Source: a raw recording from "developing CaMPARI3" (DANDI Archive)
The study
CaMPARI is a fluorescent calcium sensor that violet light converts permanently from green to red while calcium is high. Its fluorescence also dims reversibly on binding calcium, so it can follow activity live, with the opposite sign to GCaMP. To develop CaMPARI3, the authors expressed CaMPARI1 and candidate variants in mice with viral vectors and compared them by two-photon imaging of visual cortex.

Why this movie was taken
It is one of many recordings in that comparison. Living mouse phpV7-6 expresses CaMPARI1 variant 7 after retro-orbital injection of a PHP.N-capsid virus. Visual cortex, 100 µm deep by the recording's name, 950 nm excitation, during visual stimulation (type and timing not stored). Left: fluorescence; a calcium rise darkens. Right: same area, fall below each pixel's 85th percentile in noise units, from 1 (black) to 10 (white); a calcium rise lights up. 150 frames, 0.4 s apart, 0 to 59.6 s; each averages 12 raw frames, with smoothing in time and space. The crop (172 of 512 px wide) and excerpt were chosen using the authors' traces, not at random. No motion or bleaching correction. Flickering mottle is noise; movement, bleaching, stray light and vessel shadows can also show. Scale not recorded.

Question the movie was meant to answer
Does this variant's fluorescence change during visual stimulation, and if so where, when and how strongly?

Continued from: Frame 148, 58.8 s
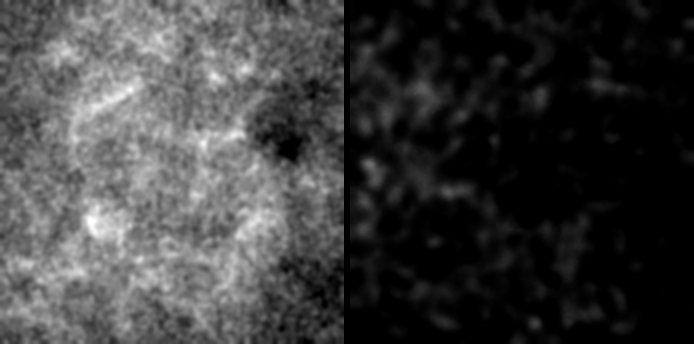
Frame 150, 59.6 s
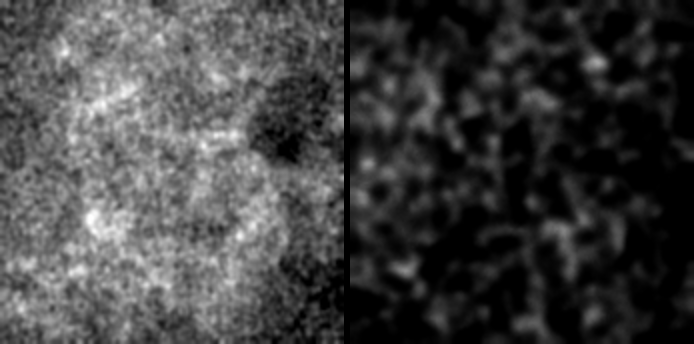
The neurons show no convincing new local calcium event as the movie ends. Weak dimming grows from 58.8 to 59.6 s into patches across almost the whole field. The last frame is visibly grainier, probably because smoothing in time has fewer neighbours to average at the end, which explains much of the mottle. The average fluorescence also falls by nearly 2% from 58.4 s, however, so some of the dimming is real. A small calcium load shared by the neuropil, or less light collected from the tissue, could cause it.

The bright irregular structure stays bright with almost no dip over it, so its sensor remains near the calcium-poor state. The long dendrite-like segment pales and breaks up, and both spots near the vessel fade, with a compact dip on the nearer one. The short process stays distinct, so noise or focus explains these losses at least as well as calcium.

Overall, this variant probably reported two strong, brief transients at the irregular structure, near 19 and 27 s, with weaker dips there at the start and near 55 s. Whether vision drove them cannot be judged without stimulus times.

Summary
In these superficial visual cortex neurons, calcium enters through voltage-gated channels and synaptic receptors. Calmodulin in the sensor binds it and dims the fluorophore until pumps and exchangers clear the ion. Much of the tissue stayed near the calcium-poor state for the minute, though the whole field dimmed together by up to 4% several times, for example near 12.4, 42, 51, 57 and 59.6 s. A dip beside the shadowed corner (8.4 to about 14 s) overlapped one of these.

The best activity candidate was the bright irregular structure, probably a few processes or a small soma. It was already dimmed at the start and recovered by about 4.4 s. It dimmed again from 12 s, became a forked dip at 18.0 s, saturated the fall map at 19.2 to 19.6 s and was mostly recovered by 21 s. Another rise began by 25.2 s, peaked at 27.2 s and cleared by 28.8 s. A last, weaker dip (53 to 58 s, deepest at 55.2 s) came with a second patch in neuropil and signs of refocusing.

A small process near the vessel dimmed repeatedly from about 28 s, every few seconds and more deeply later, without shifting sideways appreciably.

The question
The movie answers partly. Fluorescence did change locally and reversibly: the bright irregular structure fell by about 16% at 19.2 s and 15% at 27.2 s, and by 9 to 12% at 2.4 s and 55.2 s. These are fractions of recorded brightness; the detector's offset is unknown, so the true fractional changes may be larger. Both strong dips touched the map's ceiling of 10 noise units. Half the loss was regained within about 1 s, although each time point averages 12 raw frames, so faster kinetics are hidden. That is quicker than calcium leaves purified CaMPARI1 (PMC6202339). The tissue slid sideways very little, and elsewhere it looked as sharp at both strong peaks as at other times, so calcium is probable; a local axial shift is not excluded. Whether vision caused any event cannot be answered without stimulus times. An excerpt chosen for activity also cannot show how often this variant responds.

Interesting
1. The first strong dip kept a forked outline within weaker neuropil dimming. It could be a dendritic branch point loading with calcium, perhaps near a soma, but one arm overlay no brighter process. Confidence is moderate for local activity and low for the anatomy. A motion-corrected recording with a structural label and a z-stack would test it.

2. All the dips at the structure had a focal core within a halo of weaker neuropil dimming that faded gradually outward. Shared input might accompany firing of one process, or an active cell could lie just outside the plane. Confidence is low. Imaging several depths at once, and aligning many repeats to stimulus onset with a calcium-insensitive second fluorophore, would separate these.

3. The small process near the vessel dimmed by 7 to 15% again and again, often while its partner stayed bright. It could be an active bouton, or an oblique process moving in depth with the vessel; axial shifts of a few micrometres alter the brightness of structures this small (PMC7318612). I cannot choose between them. Measuring vessel diameter with an injected dye, imaging several planes quickly and using a calcium-insensitive sensor mutant would decide.

